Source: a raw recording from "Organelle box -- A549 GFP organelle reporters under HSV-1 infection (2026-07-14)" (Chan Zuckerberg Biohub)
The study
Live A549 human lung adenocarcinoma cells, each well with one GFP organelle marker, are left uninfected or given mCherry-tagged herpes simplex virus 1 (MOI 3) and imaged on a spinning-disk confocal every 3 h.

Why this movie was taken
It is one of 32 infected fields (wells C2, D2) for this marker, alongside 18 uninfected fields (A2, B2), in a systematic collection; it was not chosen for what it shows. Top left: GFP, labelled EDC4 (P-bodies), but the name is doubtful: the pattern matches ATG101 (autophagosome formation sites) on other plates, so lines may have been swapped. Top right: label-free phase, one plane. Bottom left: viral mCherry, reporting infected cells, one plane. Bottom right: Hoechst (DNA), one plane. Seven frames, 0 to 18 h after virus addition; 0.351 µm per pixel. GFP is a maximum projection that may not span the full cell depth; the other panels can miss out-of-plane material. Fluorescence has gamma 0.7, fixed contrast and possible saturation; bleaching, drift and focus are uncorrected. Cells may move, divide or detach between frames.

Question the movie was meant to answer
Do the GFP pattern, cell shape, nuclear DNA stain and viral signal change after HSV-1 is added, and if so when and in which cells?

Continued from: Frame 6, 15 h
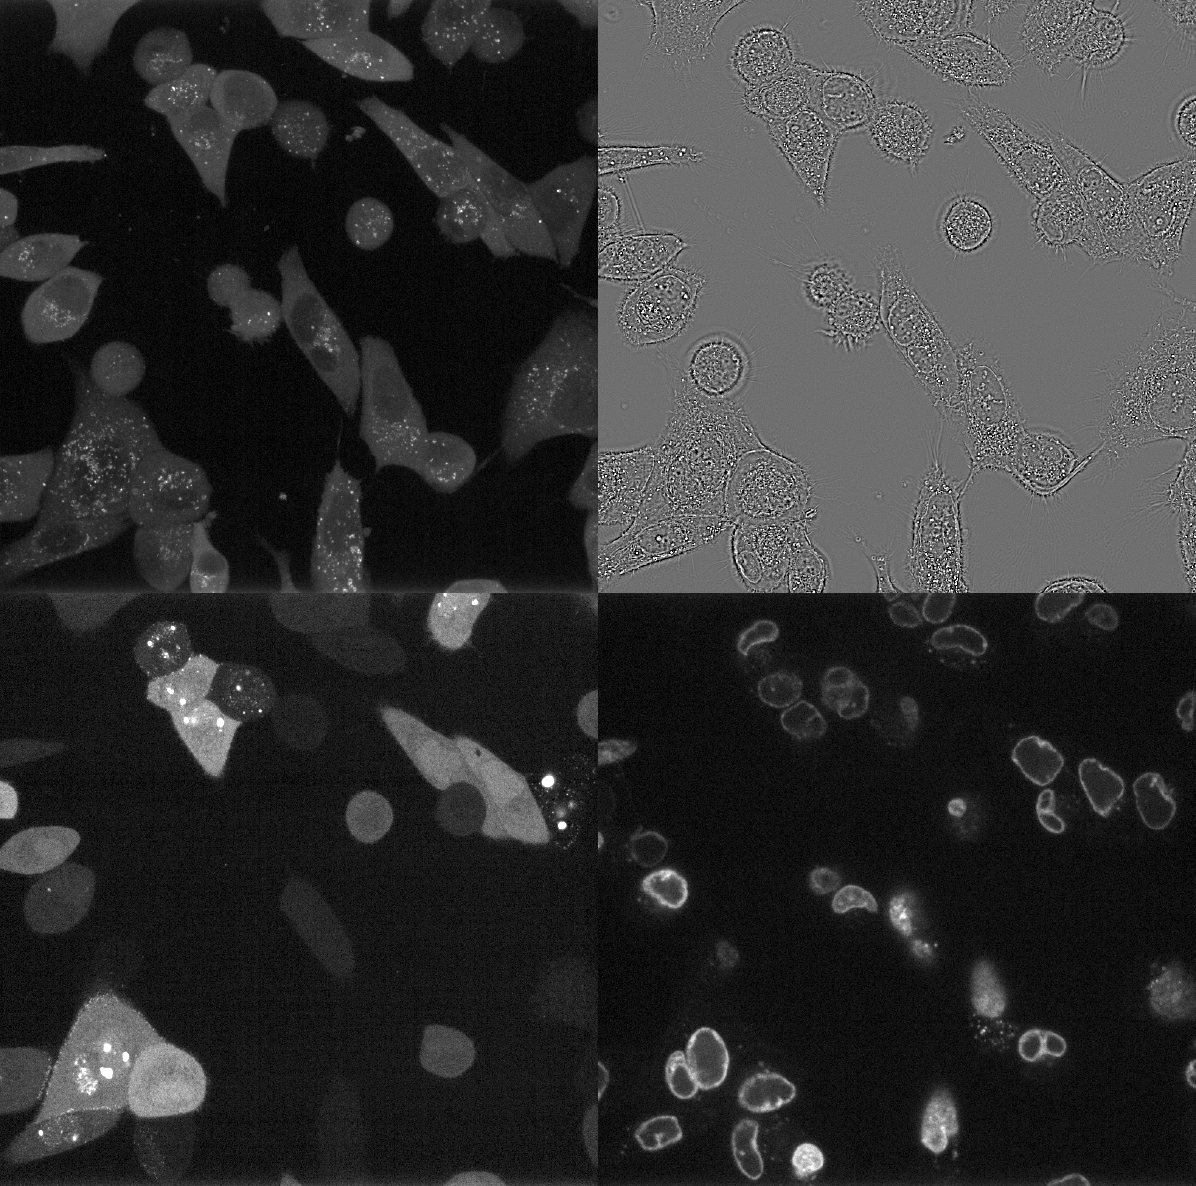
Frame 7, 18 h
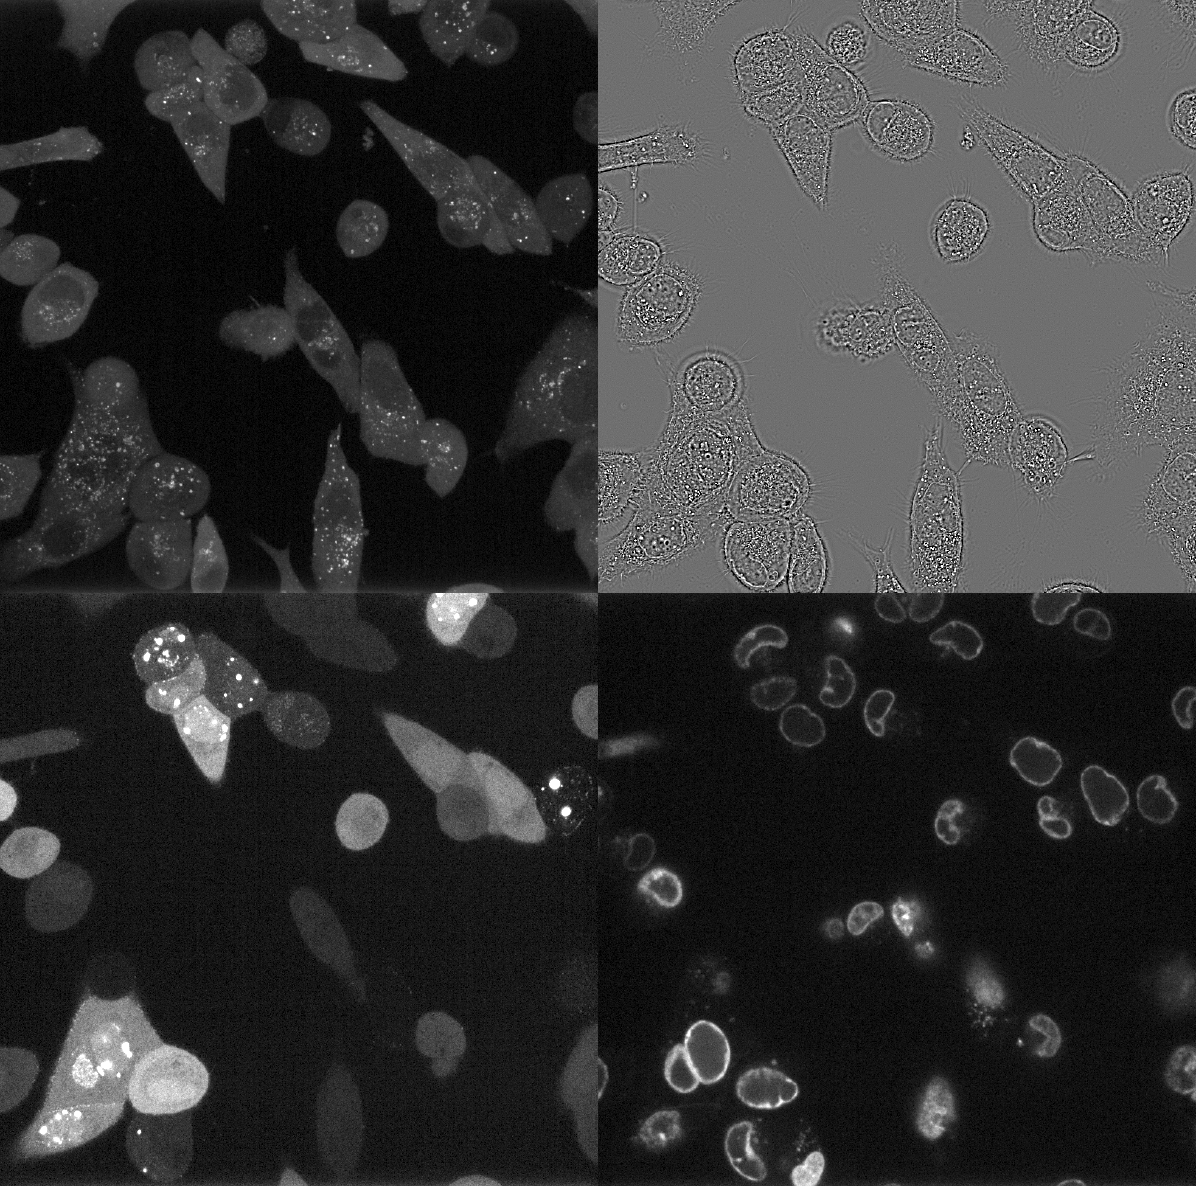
Infection is moving further into its late phase, with viral protein building up inside nuclei. In the lower-left group and the lowest upper-cluster cell, mCherry now outlines a nucleus-shaped area, and the smaller nucleus of the large lower-left cell is packed with bright specks that were fewer at 15 h. Across the field, about three quarters of the brightest specks lie within Hoechst outlines. That suits viral protein accumulating in the nucleus; if the tag is on a capsid protein, such foci need not be capsids, since fluorescent VP26 can aggregate without them (PMC3432071). One plane cannot exclude some specks lying above or below.

Specks have multiplied in the upper rounded cell, both within and beside its indented nucleus. Its more distant neighbour, at most faintly positive at 15 h, has brightened, with fine specks beside a now clearly rimmed nucleus, as expected if infection is advancing in that cell too.

The free sphere has brightened, and its compact nucleus now appears lobed and hollow, though it may have turned or come into focus. The speckled cell beside the elongated pair has rounded up, while the two contracted central cells remain mCherry-negative.

GFP puncta persist even in strongly positive cells, so late infection has not abolished them; their identity remains unresolved.

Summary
HSV-1 delivers its DNA to the nucleus, expresses and copies it there, and turns the nucleus into a factory for new capsids. At 0 h these A549 cells formed a spread sheet with textured oval nuclei and no mCherry. Between 3 and 6 h they withdrew lamellae and lost neighbour contacts, still without clear reporter, and cell-covered area fell from 76% to 57%, then 35% by 12 h. By 9 h a minority expressed mCherry, and several nuclei had a Hoechst rim around a dark interior, probably because growing replication compartments pushed host chromatin outward. From 12 to 18 h mCherry brightened and reached most cells, and hollow nuclei became common. From 9 h onward most of the brightest mCherry specks lay inside nuclear outlines, which suits viral protein concentrating in the nucleus. Many cells had rounded, yet several strongly positive ones stayed spread. GFP puncta persisted throughout, scattering in some cells and clustering in others; one cell showed a thread-like GFP network at 12 h only. Whichever structure they mark was rearranged rather than abolished.

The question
This movie, with controls, answers most of it. Viral signal clearly changes: no clear signal through 6 h, a minority at 9 h, widespread but uneven at 15 and 18 h. Hoechst clearly changes too, from textured at 0 h to rimmed at 9–18 h, beginning by 6 h in the elongated pair; comparably hollow nuclei were not found in the uninfected frames measured. Cell shape changes by 3–6 h in most cells, before clear reporter. Two uninfected fields instead spread further over 18 h, and two other infected fields also contracted, so the change is associated with virus exposure, though not with each cell's reporter level. The GFP change is partly resolved: countable puncta in the field roughly halved while uninfected fields did not decline overall, but density per cell area held steady, so crowding in contracted cells, cells leaving the field, focus and uncertain marker identity prevent calling it true loss.

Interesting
1. A large right-hand cell showed a dense thread-like GFP network around and across its nucleus at 12 h, with only puncta before and after. The GFP protein may briefly have bound an organelle or filament system, perhaps mitochondria. The pattern is clear, but it is one cell in one frame, so its link to infection is unknown. Imaging every few minutes with mitochondrial and cytoskeletal dyes, after confirming the marker, would test it.

2. Some cells carry bright mCherry specks with little diffuse signal, notably the one beside the elongated pair from 9 h, whereas others are diffusely bright. The brightest specks mostly lie inside nuclei, so nuclear clusters of viral protein are likelier than degradative vesicles, but why diffuse signal differs is unknown. Confidence is moderate, given one plane. Z-stacks with capsid, ICP8 and LAMP1 staining would test this.

3. Chromatin rims can precede clear reporter: the elongated pair was partly rimmed at 6 h and mCherry-positive at 9 h, and one left-hand cell was rimmed at 9 h and positive at 12 h. Hoechst might therefore flag infection earlier. Confidence is moderate, given single-plane imaging. Tracking nuclei every few minutes with an ICP4 or ICP8 reporter, with and without a viral polymerase inhibitor, would test it.

